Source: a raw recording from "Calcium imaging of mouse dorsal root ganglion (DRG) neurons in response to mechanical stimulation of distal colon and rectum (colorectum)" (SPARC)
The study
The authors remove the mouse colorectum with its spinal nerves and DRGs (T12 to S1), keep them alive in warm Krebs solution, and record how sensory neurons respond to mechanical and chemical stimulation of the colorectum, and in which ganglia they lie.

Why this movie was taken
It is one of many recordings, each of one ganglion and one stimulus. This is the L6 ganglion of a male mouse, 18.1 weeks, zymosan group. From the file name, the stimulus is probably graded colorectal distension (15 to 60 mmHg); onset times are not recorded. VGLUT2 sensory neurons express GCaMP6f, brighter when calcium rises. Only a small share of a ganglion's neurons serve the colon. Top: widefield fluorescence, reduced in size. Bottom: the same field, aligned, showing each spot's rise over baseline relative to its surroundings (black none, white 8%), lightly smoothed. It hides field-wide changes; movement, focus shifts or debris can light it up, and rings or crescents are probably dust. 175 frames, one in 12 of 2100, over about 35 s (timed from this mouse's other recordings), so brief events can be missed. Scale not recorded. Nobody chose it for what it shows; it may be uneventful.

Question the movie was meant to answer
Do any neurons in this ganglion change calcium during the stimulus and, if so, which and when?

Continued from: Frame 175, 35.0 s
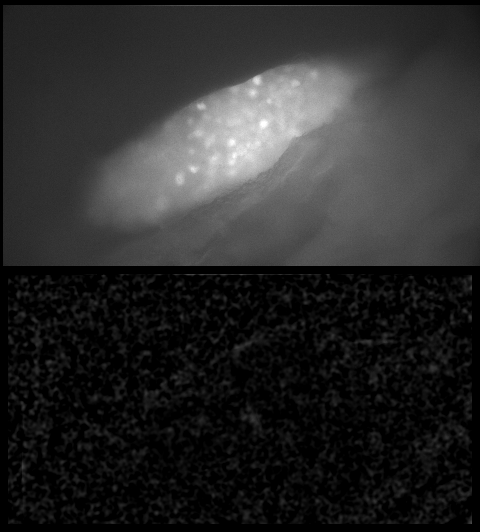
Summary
The L6 ganglion houses sensory neurons, a minority of which supply the colorectum. Stretch of the gut wall should open mechanically gated channels in their endings. Spikes reaching the soma then admit calcium and brighten GCaMP6f quickly, with a decay that usually takes 1 to 2 s in DRG somata (PMC6513768). No soma here showed that sequence convincingly.

The tissue itself was pulled four times. It shifted slightly at about 5.2 s and was held until about 10 s; was drawn out more slowly and further from about 12 s and recoiled at 16.4 s; and jumped abruptly at about 18.2 and 24.6 s, each time creeping under the load until release near 23 and 29.5 s. The pulls grew roughly as 1 to 4 to 6 to 7, then stopped, and the ganglion recovered gradually until 35 s. Four ascending holds of about 5 s match the 15, 30, 45 and 60 mmHg steps used in similar preparations (PMC6513768), so the pulls are probably the distensions, acting through the nerve, although pressure was not recorded. The rounded mid-ganglion patches and their dark partners are fixed specks. The bands at the ganglion's upper end are mostly not fixed shading and probably mark tissue sliding or stretching there.

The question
In this focal plane, no neuron gave a convincing calcium rise at any time, so there is no responder or onset to name. One soma near the lower border, toward the tapered end, brightened by 2 to 3% in the second and third pulls. It fell to baseline within about 0.2 s of each release, changed with the sharpness of the tissue around it, and stayed at baseline through most of the fourth and strongest pull, so tilt through focus explains it better than firing. The frames at 22.9 and 24.9 s show why movement misleads here: strong change signals appear, but they are bands outside the ganglion or paired patches. No soma keeps a decaying signal after any release. In an L6 recording from a saline-group mouse, by contrast, many somata brighten during distension, several of them step by step, and fade over about a second, so strong responses of that kind would have been seen. Weak, brief or out-of-focus responses remain possible.

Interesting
1. The ganglion recorded the stimulus mechanically, with releases near 10, 16.4, 23 and 29.5 s. An L2 recording labelled as distension shows four growing shifts at nearly the same times, and a mucosal-shear recording of this same ganglion shows no such held shifts (moderate to high confidence that these are the pressure steps). Recording colonic pressure alongside the images, then repeating with the colon detached, would test it.

2. The ganglion was displaced abruptly without detectable somatic calcium entry. These somata, and axons near them, may tolerate modest traction without strong firing (low to moderate confidence, since strain was not measured and small signals could be missed). Controlled pulls on the nerve, with axonal recording and a high-potassium check that GCaMP6f responds, would test it.

3. Silence is unexpected in L6, which held about 91% of the colorectal afferents recorded from L5 to S1 (PMC6513768), and in a zymosan-group animal. The colonic afferents may lie in another focal plane, or their axons may have failed to conduct after dissection or under traction (low confidence: one plane, one run). Imaging other depths while stimulating the pelvic nerve electrically, then repeating the distension, would separate these.

